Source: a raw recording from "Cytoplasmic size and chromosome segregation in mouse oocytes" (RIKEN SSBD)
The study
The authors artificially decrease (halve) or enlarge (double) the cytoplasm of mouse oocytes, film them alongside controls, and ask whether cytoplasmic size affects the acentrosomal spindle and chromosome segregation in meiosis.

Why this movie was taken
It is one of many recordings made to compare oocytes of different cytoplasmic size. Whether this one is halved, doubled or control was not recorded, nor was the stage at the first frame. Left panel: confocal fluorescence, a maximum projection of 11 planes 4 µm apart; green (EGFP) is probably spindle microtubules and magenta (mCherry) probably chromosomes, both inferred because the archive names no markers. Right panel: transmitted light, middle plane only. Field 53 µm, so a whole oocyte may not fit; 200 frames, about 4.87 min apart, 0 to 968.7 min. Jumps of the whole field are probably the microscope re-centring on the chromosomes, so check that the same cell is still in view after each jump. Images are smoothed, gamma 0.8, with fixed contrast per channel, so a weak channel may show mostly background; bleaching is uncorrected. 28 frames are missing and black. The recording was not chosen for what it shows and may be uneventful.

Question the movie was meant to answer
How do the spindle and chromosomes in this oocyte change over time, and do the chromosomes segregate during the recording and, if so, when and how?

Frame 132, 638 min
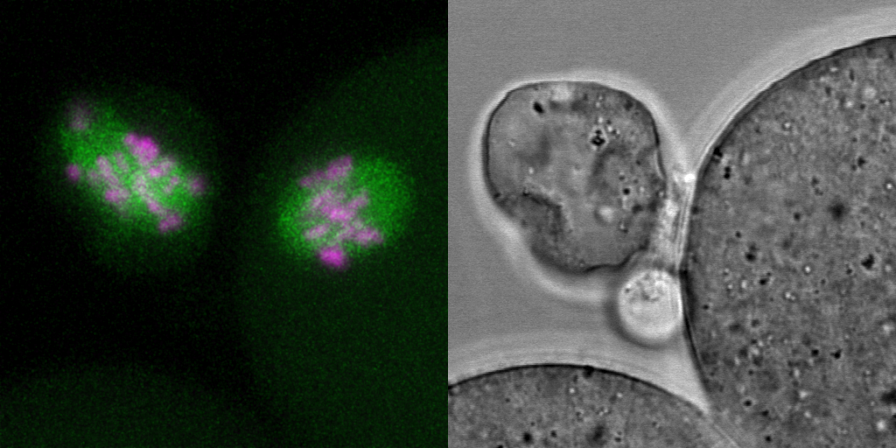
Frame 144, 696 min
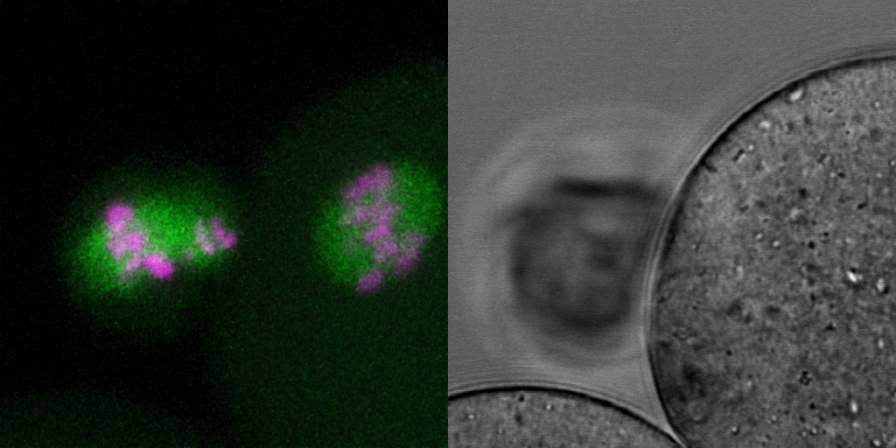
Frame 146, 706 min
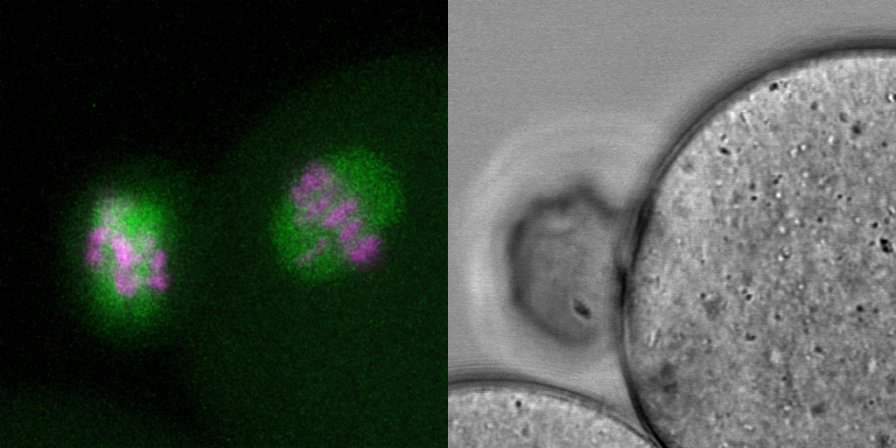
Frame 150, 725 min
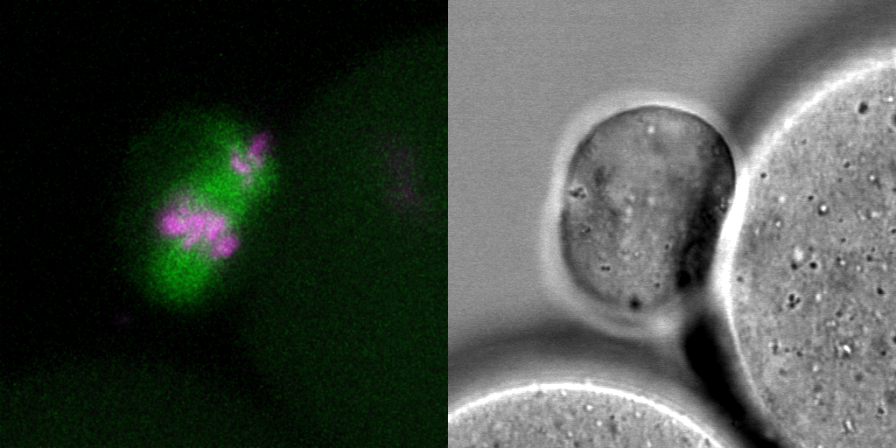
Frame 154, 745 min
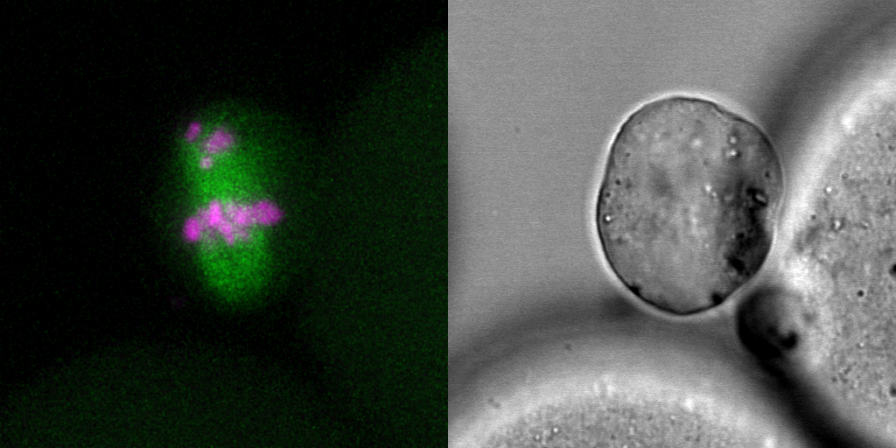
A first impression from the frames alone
Two cells of very different volume from one division build meiosis II-like spindles of similar length but different reliability. Seen: the polar body (about 21-25 µm across) and the oocyte (about 60 µm) both assemble bipolar spindles, about 18-24 and 19-20 µm long in projection. The polar body's presumed microtubule signal often looks at least as bright. The oocyte gathers its dyads in a belt, while the polar body leaves several at one pole for over an hour. Inference: the pair is a natural size comparison within one recording. Spindle length does not simply follow volume here, yet alignment is worse in the small cell, opposite to a simple expectation that less cytoplasm improves segregation. Unequal inheritance of microtubule-organizing material, geometric confinement or polar body deterioration could be responsible.

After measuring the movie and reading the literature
One polar body lines up chromosomes late
In one mouse egg recording, the tiny cell cast off at the first division built a spindle about as long as the egg's in roughly a twentieth of the volume, and kept several chromosomes stuck at one end for more than an hour before they joined the rest, but the other recordings do not show that small size is the reason.

What limits this finding comes first. Only one of three polar bodies completed alignment on film, only one of three sister pairs shows the small cell doing worse, and no test of cause was possible.

In the main movie both products of the first division enter a meiosis II-like state. The polar body is about 23 µm across and the oocyte 59-65 µm, a volume ratio near twenty. Their projected spindles are similar: 15.5 and 14.6 µm in fifteen matched frames, 15.0 and 17.0 µm in six later ones. The measure gives 22-25 µm for a double-nucleus cell, so it can detect larger spindles. These are two-dimensional lower bounds from one pair. The brighter polar body spindle is mostly optical, because the chromosomes brighten nearly as much.

The polar body's chromosomes spread toward the poles from about frame 131. Four or five remain at one pole until about frame 160 and join the plate by frame 168-170. Spread along the spindle falls from 3.5 to 1.3 µm, and the farthest chromosome signal from 10.1 to about 6 µm, while total chromosome signal stays steady through the joining. It then falls about 10%, so one or two chromosomes could be missing late. The first reader's account stops at misalignment; the cell is late rather than unable.

The sister comparison is less secure. The oocyte looks gathered by frame 135, but its chromosome signal drops 15-25% then, so chromosomes may have left the truncated stack. A thin plate is seen at frames 170-173. The safer yardstick is published: congression in normal oocytes takes 70 ± 20 min, after some chromosomes move up to 15 µm poleward (PMC6680117). This polar body took roughly 180-190 min.

Other movies argue against a size rule. In L30 the polar body stays scattered and deteriorates, but its oocyte also holds a group at one pole at frames 181-187. In L43 the polar body shows no lasting plate before leaving view.

Seen, then: a long spindle and late congression in one polar body. Untested: whether poor fitness, shared stress, confinement or unequal inheritance slowed it. It does not contradict the study's claim, since a polar body is not a halved oocyte and its chromosomes were not seen to segregate. That volume alone does not set mammalian meiotic spindle size is already argued (PMC4728387). The source abstract does not mention this, and the full text was unreachable.

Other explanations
1. Variation or stress common to both cells (culture, light, marker expression, oocyte handling), not size: the L30 oocyte is also misaligned late. About 0.25.
2. Confinement: a 17-22 µm spindle (25% threshold) nearly fills a 23-25 µm cell. For: the spindle shortens from about 17 to 15.5 µm as the cell rounds and the plate forms. Against: it aligns in the same small volume. About 0.2.
3. Unequal inheritance of microtubule-organizing or correction factors. For: possible small early EGFP excess. Against: most of it follows the chromosome channel. No marker. About 0.15.
4. Projection, focus or truncated stack. It cannot create the well-separated polar group, followed frame by frame at stable total signal. It could hide oocyte chromosomes in frames 135-148 and so exaggerate the sister difference. About 0.05 for PB misalignment, about 0.3 for the size of the sister contrast (a separate question).
5. 'Less cytoplasm worsens segregation', against the study's claim: not supported; no PB segregation was filmed and a PB is not a halved oocyte.

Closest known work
Nearest opened: PMC6680117 (passages read). Live mouse oocytes from anaphase I to metaphase II. Same: chromosomes move to the poles and then congress, 70 ± 20 min. Differs: follows the oocyte and calls the first polar body 'deteriorating'. Left as new: the same sequence filmed inside one polar body, slower, with its spindle length beside its sister's.
PMC4728387 (passages read): ooplasmic components rather than volume determine spindle size, from mouse/pig nuclear exchange. Same: length does not simply follow volume. Differs: whole oocytes, two species.
PMC7253481 (passages read): same field and probably similar markers (EGFP-Map4, H2B-mCherry); no polar body comparison in the passages read.
PMC3256179 (passages read): symmetric first division; the passages read do not compare MII spindles.
PMC12800424 (not opened, abstract): DNA-to-cytoplasm ratio and embryo spindles.
From memory, untested: older reports of metaphase-like spindles in mouse first polar bodies and nuclear transfer of polar body chromosomes.

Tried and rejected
- 'Small cell aligns worse' as a rule: rejected. 1 of 3 pairs shows it; the L30 oocyte is misaligned too.
- 'The oocyte aligned in under an hour, the PB in three': weakened, because oocyte signal drops 15-25% as it appears aligned.
- 'Denser microtubules in the PB': mostly rejected, the chromosome channel differs almost as much.
- EGFP sums as spindle mass: not used, confounded by depth.
- Frames 150-165 as a sister comparison: rejected, oocyte largely out of the stack. Frame 167 excluded for the same reason.
- Circle fits for L30 frames 50, 90, 178, 148 and main frame 154: visibly wrong, not used.
- Merged or edge-cut clusters in a check (L30 frame 175, L43 frames 158-159): not used.
- Length-measure control: about 20 µm for this cell's metaphase I spindle and 22-25 µm for the double-nucleus cell.

